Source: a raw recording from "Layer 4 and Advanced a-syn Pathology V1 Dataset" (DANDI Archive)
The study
Alpha-synuclein preformed fibrils, which seed Lewy-like aggregates, were injected into mouse primary visual cortex (V1). Neuronal calcium was then imaged in vivo to follow layer 4 activity 3-6 months after injection and, in other mice, activity at an advanced stage of pathology.

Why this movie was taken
It is one of many runs in the collection, not chosen for its content. It is a spontaneous activity run in live Scnn1a-Cre:GCaMP8s mouse 1778, 3 months after injection, 300 µm deep. The file does not say whether this mouse got fibrils or was a control. Two-photon GCaMP8s, targeted mainly to layer 4 excitatory neurons, brightens when they fire; it does not label aggregates. Left: fluorescence at fixed contrast. Right: same field, dF/F above each pixel's 30th percentile in this clip, 0% (black) to +90% (white); fine speckle is noise and embossed edges are tissue motion. The clip covers 59.6 s in 150 frames (0.4 s apart, each averaging 4 raw frames at 10 Hz), from raw frames 54-653 of 3000. Frames were rigidly aligned and smoothed; brief events may be blurred. No scale is recorded; orientation is uncertain.

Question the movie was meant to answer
What spontaneous calcium activity, if any, occurs in this field, in which places, when, and is any of it shared between places?

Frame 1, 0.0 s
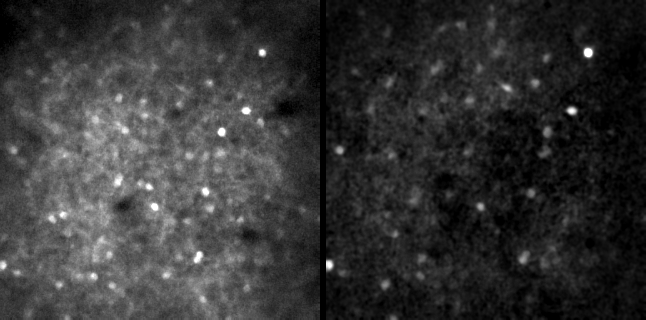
Excitatory neurons, mainly of layer 4, are being recorded in the visual cortex of a live mouse. Known wiring gives these cells input from the visual thalamus and from each other, and they pass signals largely to layer 2/3. When they spike, calcium enters through voltage-gated channels and binds GCaMP8s; the signal then decays as calcium is pumped out. The compact bright spots are probably cell bodies, the haze between them is dendrites and axons (neuropil), and the dark gaps are probably blood vessels, which carry no sensor.

With no stimulus given, the run tests which cells fire through ongoing network drive, and whether they do so together. In other work, alpha-synuclein aggregates disturb synapses and excitability, but aggregates are not visible here and this mouse's treatment is unknown.

At the start, activity is sparse. A few well-separated cells stand strongly above their own baseline, with several weaker ones scattered among them, while the neuropil is only faintly raised, so there is no field-wide burst. One of the brightest cells in raw fluorescence is only about 40% above its own baseline. Most of its brightness is therefore there at rest, perhaps from high sensor expression or raised resting calcium, with some firing on top. A single frame cannot show whether the active cells began firing together.

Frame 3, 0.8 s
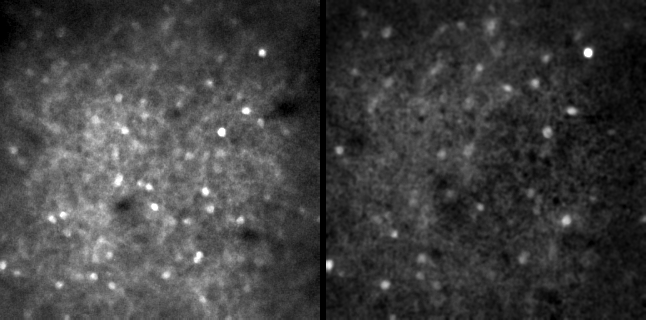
Individual neurons are switching in and out of activity on their own schedules rather than as a group. A cell beside one of the probable vessels, silent at the start, lights up by 0.4 s and is slightly brighter at 0.8 s, so it has probably fired a short series of spikes. Meanwhile the second-brightest starting cell and several weaker ones fade, as expected when firing stops or slows and calcium is pumped out. Because neighbours rise while others decay, a single shared drive to all of them is unlikely. The brightest cell stays at the top of the display range, so changes in its firing could be hidden.

The neuropil also lifts slightly across much of the field, most clearly on the side away from the brightest cells. This may be weak, shared activity in many dendrites and axons, but it is small, and a slight shift in focal depth could contribute. It has not recruited most cell bodies.

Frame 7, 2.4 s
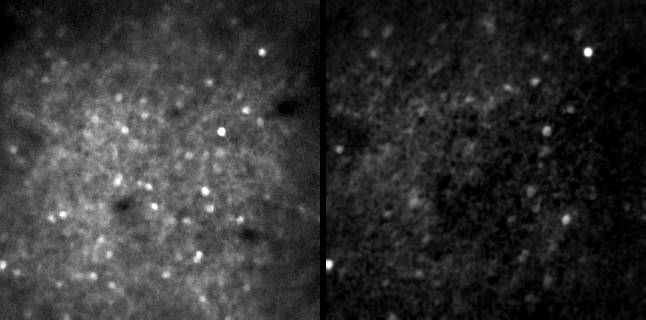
The local network is quieting, and most of the cells still active seem to be sustained by their own firing. The neuropil signal holds through about 1.2 s, then falls by 1.6 s and stays low, most clearly on the side with the brightest cell. Several weakly active cells fade over the same period. A drop in shared synaptic input could explain this, although a slight focal shift could also dim many structures together.

Two active cells beside probable vessels behave differently. One dims steadily, as expected when spiking stops and calcium is cleared. The other drops to about half its height by 1.6 s, then brightens again through 2.4 s, probably from a new group of spikes. Because it recovers while the neuropil remains low, general refocusing is a less likely explanation.

The brightest cell and one at the field's edge stay high throughout. In fly visual neurons GCaMP8s loses half its signal in about 0.2 s (PMC10060165), so repeated firing probably maintains them, though persistently high calcium is possible. The brightest cell's raw fluorescence has nevertheless eased by about a seventh under its dF/F ceiling, so its firing is probably already slowing.

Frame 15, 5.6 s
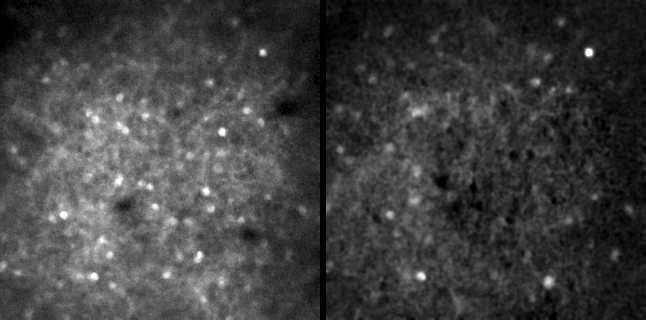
Activity is passing from one small set of neurons to another, and a weak rise shared across the neuropil arrives at the end. One weakly active cell on the brightest cell's side surges to its highest level at 3.2 s and is well down by 3.6 s, which suggests a brief burst. The edge cell starts to fall at 2.8 s and then fades steadily, so its earlier signal was probably sustained by firing that has now stopped rather than by fixed high calcium. The recovered cell beside a vessel peaks at 3.6 s, holds until about 4.8 s, then declines.

New cells join at different times. One brightens gradually through 4.4 s and stays up, suggesting repeated spikes, while two well-separated cells rise together between 4.4 and 5.6 s. That overlap could reflect common input or chance.

At 5.6 s the neuropil and a few nearby spots lift over much of the field, most clearly on the side away from the brightest cell, which remains saturated in dF/F. Shared synaptic drive is plausible, but the tissue shifts slightly in this frame and several cells dim, so a focal change may contribute.

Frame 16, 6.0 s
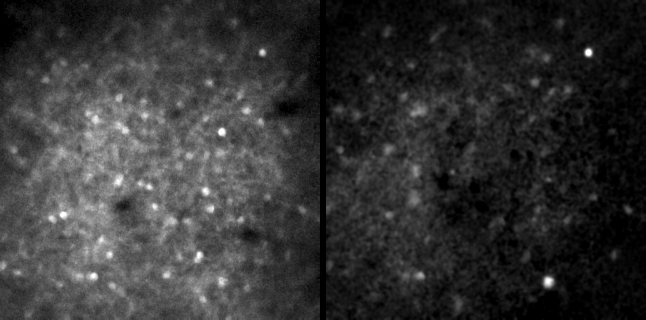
The shared neuropil signal collapses within 0.4 s, while one neuron near the edge of the field keeps firing against that trend. Dendrites and axons dim over most of the field, keeping a weak residue mainly on the side away from the brightest cell. A brief volley of synaptic input that then ended could do this, since GCaMP8s decays quickly after a small calcium rise. Because the rise came with a tissue shift, a temporary focal change remains an equally good explanation.

Two neurons that were both bright at 5.6 s now diverge: one brightens, probably from further spikes, while the other fades as its calcium is cleared. Their overlap therefore did not reflect lasting common drive. Several weaker cells also fade, and the brightest stays saturated.

A few cells in the central field remain below their own baseline in both frames, from reduced firing or a slight displacement out of focus.

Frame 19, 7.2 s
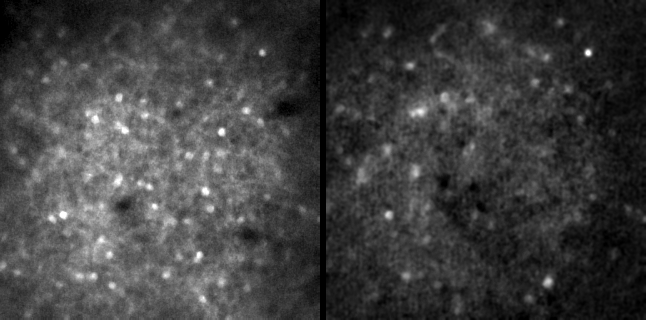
Activity passes to a new set of neurons, mainly on the side away from the brightest cell, before the neuropil rises again. A small group there, already weakly active, strengthens by 6.4 s and stays up, and a nearby cell grows through 7.2 s. Two others on that side become clear by 6.8 s. These staggered rises suggest repeated spiking in locally linked cells, though chance overlap is possible.

Meanwhile, the edge neuron that brightened at 6.0 s fades stepwise, as expected when spiking stops or slows and calcium is cleared. The brightest cell also dims in raw fluorescence while remaining near the dF/F ceiling, so its firing has probably slowed, which argues against fixed high calcium.

Between 6.8 and 7.2 s, the neuropil lifts widely, reaching the brightest cell's side. Shared synaptic input could explain this, but fine texture in this frame suggests that motion may contribute. Some central dips fill in while others persist, so cell bodies do not follow uniformly.

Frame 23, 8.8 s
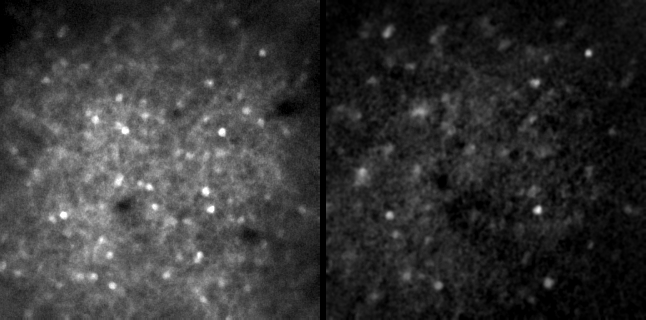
One neuron fires abruptly while the shared neuropil signal drains away around it. This cell, on the brightest cell's side of the field, is barely above baseline at 8.0 s, near its maximum at 8.4 s and slightly dimmer by 8.8 s. That fits a brief burst of spikes followed by calcium clearance, and a general refocusing would not lift one cell so selectively.

The neuropil stays raised through 7.6 s, then falls in steps to 8.8 s, more slowly than the collapse at 6.0 s. Waning synaptic input could produce this decline, though slow focal drift remains possible. The small group that strengthened earlier fades over the same period, so its firing may have depended on that input.

Other cells go against the trend: two on the far side strengthen from 8.4 s, and two separated cells become clear at 8.8 s. The brightest cell finally drops below the dF/F ceiling, supporting slowed firing.

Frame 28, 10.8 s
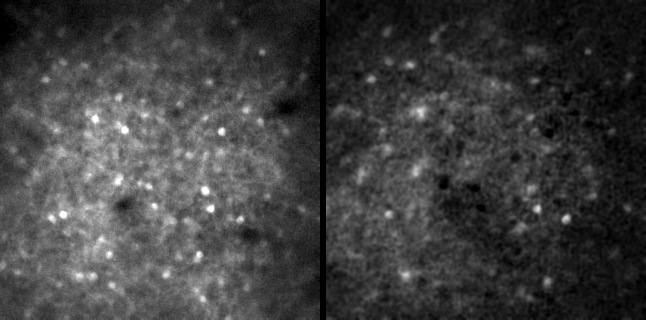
Firing keeps changing hands between individual neurons, while a weak neuropil signal waxes and wanes beneath it. One cell beside a probable vessel, barely raised at 9.6 s, lights up by 10.0 s and stays bright through 10.8 s, which suggests a burst of spikes. The two strongest cells at 8.8 s take different courses. One fades steadily, consistent with calcium clearance after firing stops. The other drops through 9.6 s, then partly recovers, probably from renewed spikes. A cell on the far side climbs to a peak at 10.0 s and dims sharply by 10.4 s, so these cells do not share one drive.

The neuropil rises on the far side at 9.2 s, recedes at 9.6 s, and is widely raised again by 10.8 s, when two far-side cells are also brighter. Shared input is plausible. However, several compact spots, mostly central, fall below baseline from 10.0 s alongside motion-like texture, so a slight focal shift may contribute to both changes. The neuron that looked brightest at rest has also sunk, from about 50% in the first second to its own baseline by 10.8 s. Its early signal was therefore partly activity that has since stopped.

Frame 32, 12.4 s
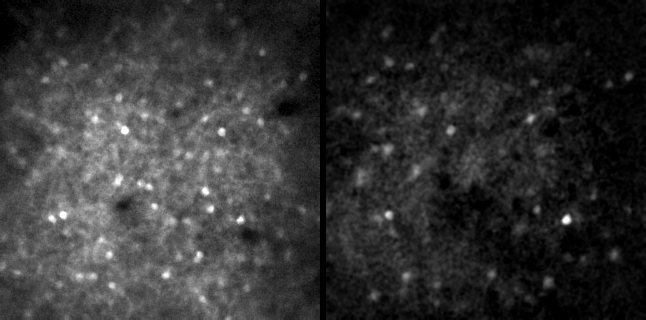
Several well-separated neurons become active almost together while the shared neuropil signal ebbs. Two cells, only faintly raised at 11.2 s, are clear by 11.6 s, when an edge cell and a few weaker spots also appear. A brief common input could recruit such a subset, but several other cells dim in raw fluorescence at that moment, so a small focal shift may explain part of the synchrony. The first two stay visible through 12.4 s, which suggests more than a momentary displacement.

The neuropil falls by 11.2 s, lingering longest on the far side. A diffuse central patch appears by 11.6 s and persists, perhaps from local dendrites and axons.

The active cell beside a probable vessel dips at 11.2 s, then climbs to the dF/F ceiling by 12.4 s, probably from renewed spiking. Its close neighbour stays bright until 12.0 s, then drops sharply, so even adjacent neurons do not follow one drive. A strong far-side cell also fades after 11.2 s, consistent with calcium clearance.

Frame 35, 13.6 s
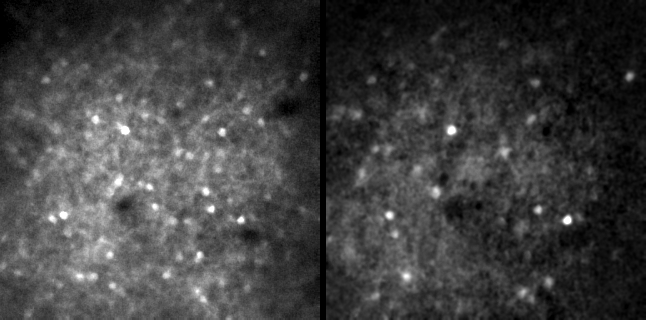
Neurons are joining activity one after another while a weak shared neuropil signal returns. A cell that was only moderately raised at 12.4 s jumps close to its maximum by 12.8 s and holds there, so it probably fired a burst and kept spiking. A second cell, beside the central probable vessel, is absent at 12.8 s but clear by 13.2 s. It may have begun firing, though it borders a persistent dip, so a small displacement could contribute. A third cell builds gradually to 13.6 s, when several scattered spots, including one between two already active cells, also strengthen.

The neuropil rises in steps from 12.8 s, mostly on the side away from the saturated vessel-side cell. Growing synaptic input could raise both neuropil and these cells, but their staggered onsets suggest it recruits them unevenly, if at all. Against the trend, several small spots fade, as expected when calcium is cleared, and the central dip persists. The saturated cell stays near the ceiling, probably through repeated firing.

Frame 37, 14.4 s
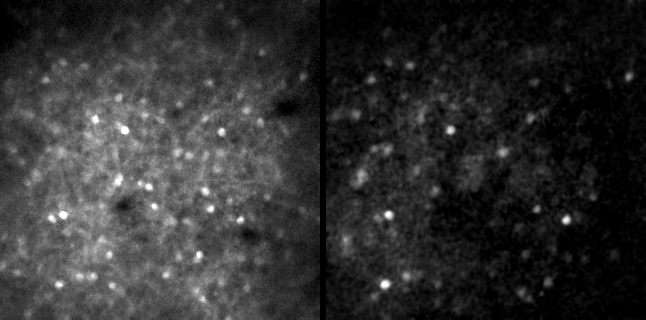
One neuron fires abruptly as the shared neuropil signal drains away. This far-side cell is not distinct at 13.6 s, faint at 14.0 s and close to the dF/F ceiling by 14.4 s, when it also stands out in raw fluorescence. A rapid burst of spikes fits better than refocusing, because its close neighbour fades over the same 0.8 s as calcium is cleared.

The neuropil falls in two steps, most completely around the central probable vessel and on the saturated cell's side. Waning synaptic input is plausible, though a focal change could contribute. The diffuse central patch outlasts its surroundings, perhaps reflecting more persistent local dendritic or axonal activity.

The cell beside the central vessel fades with the neuropil, so its appearance at 13.2 s was brief and displacement remains possible. Elsewhere, two small neighbouring cells emerge at 14.0 s and a far-side cell strengthens by 14.4 s, while several others stay active. Individual firing therefore continues without a widespread neuropil rise.

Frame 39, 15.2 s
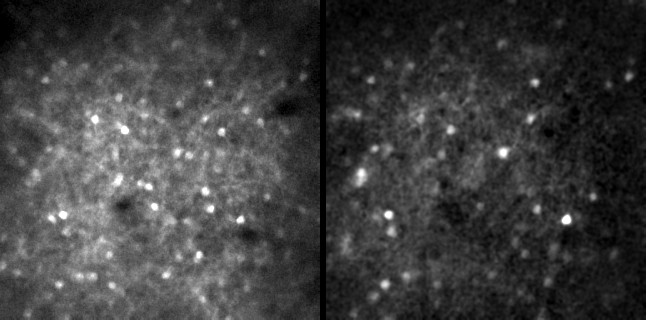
A neuron beside the diffuse central patch ramps up its firing, and a weak neuropil signal then returns around it. This cell is moderately raised at 14.4 s, clearly brighter by 14.8 s and close to the dF/F ceiling by 15.2 s, also gaining in raw fluorescence, so it probably fired repeated spikes. A far-side cell strengthens over the same 0.8 s. Their overlap could reflect common input or chance.

The far-side cell that fired at 14.4 s fades steadily, supporting a brief burst followed by calcium clearance. Another bright cell, nearer the centre, also declines, while the saturated vessel-side cell stays at the ceiling.

The neuropil lifts only slightly by 14.8 s but widely by 15.2 s, when several scattered cells also brighten, one of them next to a steadily active far-side neuron. Shared synaptic input could do this, but new sharp dips and motion-like texture appear too, so a focal shift may contribute. The central cell's earlier rise is harder to explain that way.

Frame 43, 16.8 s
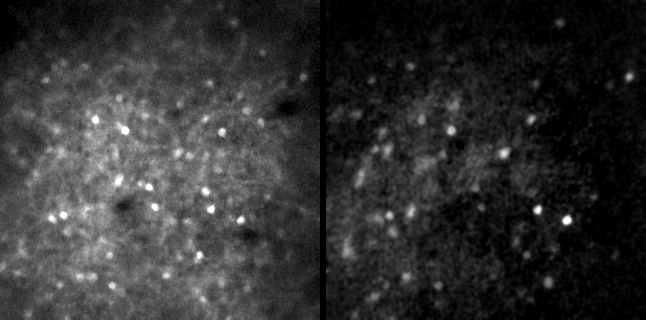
Activity is becoming more local: the neuropil drains from the saturated vessel-side cell's half of the field, mostly between 16.0 and 16.4 s, but lingers in patches on the far side. Broad synaptic input may be waning while local dendrites and axons stay active, though uneven tissue displacement could contribute. A branched, process-like far-side structure stands out at 16.0-16.4 s, possibly a dendrite of an active cell.

The saturated cell's close neighbour strengthens against this decline, reaching near the ceiling by 16.8 s, probably through repeated spikes. On the far side, one very bright neuron fades sharply by 16.0 s, as expected when firing stops and calcium clears, while a cell close by becomes distinct at 16.4 s and persists. Another far-side cell dims, then rebounds at 16.8 s, probably from renewed spiking. The neuron beside the central patch dims from 16.4 s, suggesting slowed firing, although the patch itself persists. Neighbouring cells therefore still fire on separate schedules.

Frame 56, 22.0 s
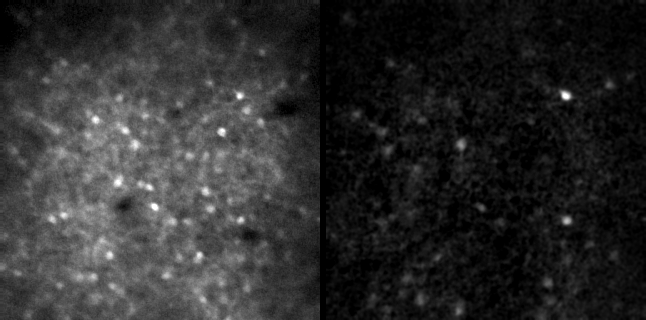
The local network quiets almost everywhere by 22.0 s, while one neuron beside the far-edge vessel fires harder. It is silent through 20.0 s, switches on within 0.4 s at 20.4 s in both dF/F and raw fluorescence, and climbs to the dF/F ceiling by 22.0 s, probably through repeated spikes. A central cell, weakly raised from 19.2 s, also becomes distinct against the falling background.

Before this, the neuropil swells widely at 17.6-18.4 s, including the saturated cell's side, drops sharply at 19.6 s, recovers by 20.4-21.2 s, then collapses to 22.0 s. Withdrawal of shared synaptic input could explain that. The fine tissue texture also loses contrast between 21.6 and 22.0 s, so a small focal shift probably contributes.

Individual cells keep separate schedules. Two adjacent far-side neurons are both bright at 18.4 s, then fade, while others nearby strengthen at 19.2-20.4 s. The saturated cell's neighbour drops by 18.4 s, yet that cell itself stays high until it clearly dims at 22.0 s, suggesting its long firing has finally slowed.

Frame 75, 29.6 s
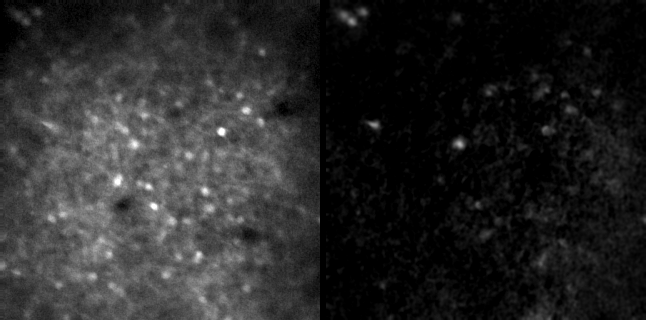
The network falls to its quietest point so far, yet a few neurons keep firing through it. Neuropil dF/F nearly vanishes across the field by 24.0 s, stays very low at 25.6 s and only weakly returns by 27.2-28.4 s. At the 24.0 s step the diffuse haze fades while the fine tissue detail hardly changes, which favours withdrawn synaptic input over refocusing, although slight tissue movement continues through the interval.

The neuron beside the far-edge vessel is at the ceiling until 23.6 s, sags at 24.0-25.2 s, rebounds at 25.6 s, then falls by about half by 27.2 s and is nearly gone by 29.6 s, so its repeated firing has probably ended. The central cell peaks at 23.2 s, fades below detection by 27.2 s and returns at 29.6 s, which suggests two separate bouts. Two cells near the central vessel take brief turns, brightest at 25.6 and 27.2 s.

A corner cluster, absent at 22.0 s, appears at 22.4 s, persists and strengthens by 28.4-29.6 s. Shared firing is possible, but tissue moving into focus could explain its joint, lasting appearance.

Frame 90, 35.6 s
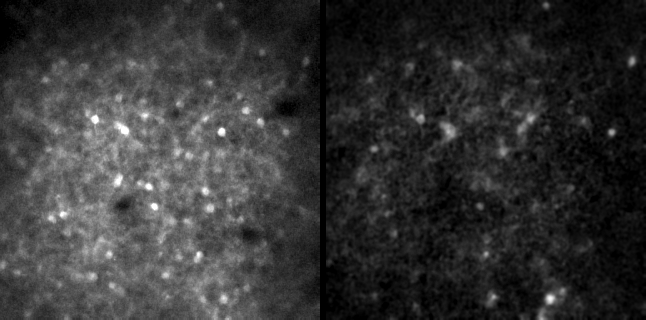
The local network falls even quieter, then a shared rise spreads through neuropil and several neurons. Neuropil dF/F almost vanishes at 31.2-33.2 s, returns weakly by 33.6 s and is widely raised at 35.6 s. Two neighbouring central neurons, faint at 34.4 s, strengthen with it in both dF/F and raw fluorescence, alongside an elongated structure that may be a dendrite. Returning synaptic input could recruit them together.

Some of this turnover is probably tissue movement. The corner cluster and an edge process fade by 31.6 s and are gone by 32.8 s, while a spot appears at the opposite edge and persists. This exchange favours the earlier idea that the cluster had moved into focus, and leaves focal change as a partial explanation for the later rise.

Firing also continues locally. A close neighbour of the far-edge vessel neuron, the same cell that was second-brightest at the start, brightens briefly at 30.4 s as the central cell fades. Another edge neuron is bright from 31.6 s onward, probably through repeated spikes, and so was active before the shared rise.

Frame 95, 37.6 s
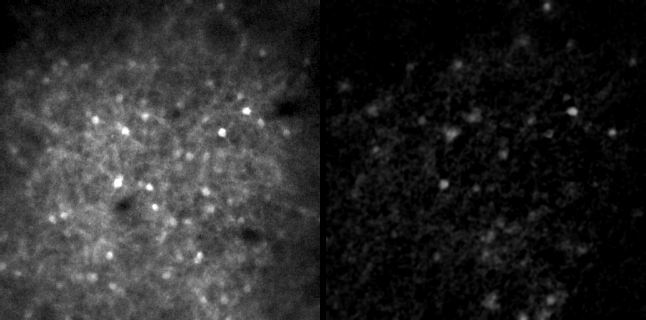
The shared rise comes apart within 2 s, while two separate neurons begin firing as the neuropil goes quiet. Neuropil dF/F dips at 36.0 s, recovers widely by 36.8 s, then falls through 37.2 s and nearly vanishes by 37.6 s. Fluctuating synaptic input is plausible, though focal movement could contribute. The neurons active at its peak fade at different rates: the elongated structure goes first, and one central neuron keeps a clear residue.

A neuron beside the central vessel becomes distinct at 36.8 s and fades over the next 0.8 s, consistent with brief spiking and calcium clearance. As it fades, another beside that vessel, barely visible at 37.2 s, becomes clear at 37.6 s, when one near the far-edge vessel also brightens sharply. Both gain raw fluorescence against the falling neuropil, favouring new spikes, although refocusing could add to their synchrony.

The edge neuron active since 31.6 s dims stepwise, so its long firing has probably slowed or stopped.

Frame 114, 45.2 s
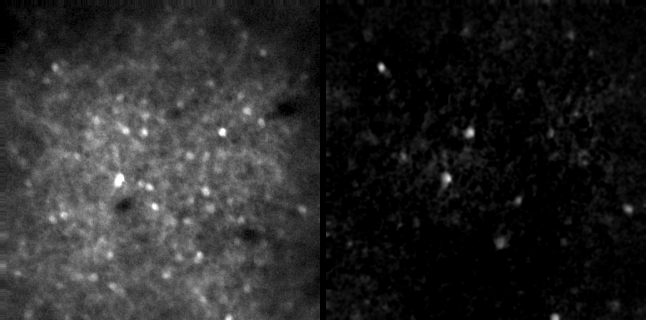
The field goes through a deep, brief dip, and separate neurons fire before, into and after it. Almost all dF/F is gone by 42.8 s and the diffuse haze has lost nearly 30% in about a second. The cells stay in register and their contrast fades only about half as much, so refocusing is unlikely. A broad loss of neuropil calcium probably contributes, perhaps with some overall dimming of the image. The neuropil is still very low at 44.0 s and returns faintly by 45.2 s.

Before the dip, the neuron near the far-edge vessel that was active at 37.6 s fades by 40.0 s. Its neighbour, the cell that looked brightest at rest, climbs from 38.4 s and stays high until 41.2 s, so it does fire in bouts. Two cells toward one corner light up together at 39.6 s and fade within about a second. Tissue shifts at 40.0 s, so displacement may exaggerate them. A different corner neuron beside them, silent at 40.4 s, fires at 41.2 s, decays through the dip and fires again at 44.0 s.

A central neuron brightens sharply at 44.8 s and one beside the central vessel by 45.2 s, in both raw fluorescence and dF/F. The first leads the neuropil's return, which favours new spikes.

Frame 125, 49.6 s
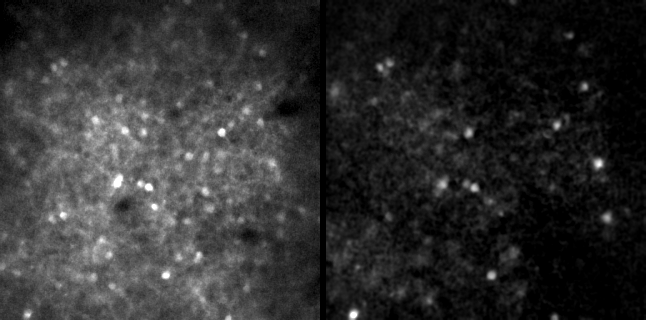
Several separate neurons fire close together near the end of this interval, without a matching surge in the neuropil. Between 48.0 and 48.8 s, two adjacent cells beside the central vessel brighten together, and two well-separated cells toward the field's edge approach the dF/F ceiling. Raw fluorescence also rises in the pair and in both of the others, while the neuropil changes little, so new spikes fit better than general refocusing. Shared input or local coupling could align them, although chance is possible. By 49.6 s one edge-side cell has dimmed clearly and the pair slightly, as calcium clears, while the other stays bright, probably still firing.

Earlier, the corner neuron that had fired at 44.0 s fires again, peaks at 46.8 s and stays strong at 47.2 s, when the neuropil briefly almost vanishes, then fades in steps. On the opposite side, one cell is bright from 46.0 to 48.8 s, then eases as a neighbour climbs to a high level, though both remain active. Nearby neurons therefore peak at different times while their activity overlaps. The neuropil returns weakly by 48.0 s, mainly away from that side; fluctuating input or focus could explain this.

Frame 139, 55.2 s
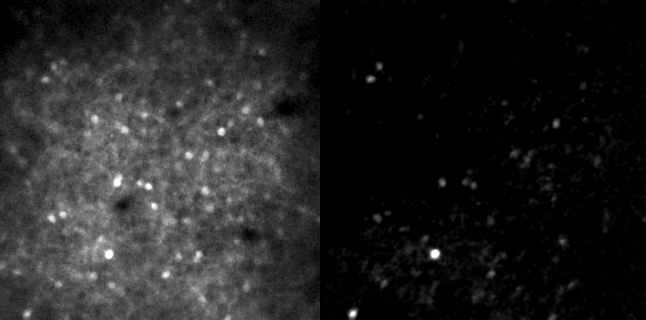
A cluster of neurons beside the central vessel becomes active together, then falls quiet as a different neuron fires abruptly. One of the adjacent pair that had dimmed at 49.6 s brightens again by 50.4 s. Its partner and a third cell follow, and all three are strong at 52.4-53.2 s, alongside a diffuse patch that may be dendrites. Local coupling or shared input could align their spikes, though the third cell's change from a diffuse glow to a compact spot may partly reflect displacement. Elsewhere, one neuron switches on within 0.4 s at 50.8 s and another by 52.8 s, both with clear raw gains, while the far-edge cells fade.

The neuropil swells to its highest since 37 s at 53.6 s, as the tissue shifts. By 54.4 s the cluster is dimming and neuropil activity persists mainly near the edge-side cell that stayed bright at 49.6 s. At 54.8 s one neuron on that side, barely raised at 54.4 s, reaches the ceiling and brightens strongly in raw fluorescence, probably from a burst of spikes. By 55.2 s most neuropil dF/F has gone; withdrawn input or a focal shift could explain this. The edge-side cell stays very bright throughout, suggesting repeated firing.

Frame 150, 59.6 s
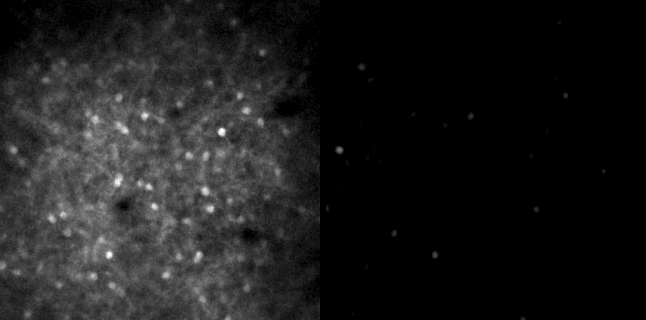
The abruptly firing neuron winds down, a different set of cells takes over, and a brief shared rise then ends in a field-wide dip. That neuron is still at the ceiling at 56.4 s, then dims steadily to a weak residue at 59.6 s, as expected when a burst ends and calcium is cleared. The edge-side cell that stayed bright since 48.8 s also fades from 55.6 s, so its long firing has probably stopped.

The neuron near the far-edge vessel that fired from 20.4 s fires again, switching on at 56.4 s while the neuropil is almost silent, which favours new spikes. An opposite-edge cell follows at 57.6 s. The neuropil lifts first on the vessel's side, then widely by 58.0 s, when a cell in the upper central field joins. Shared input could recruit these cells, although the first onset precedes the broad rise.

By 59.6 s nearly all dF/F disappears and raw background dims too, resembling 42.8 s. The haze again fades more than the cells, and the tissue pattern stays in place, so refocusing is unlikely. Withdrawn neuropil activity is plausible, but overall dimming cannot be excluded, and dF/F shows only rises above baseline.

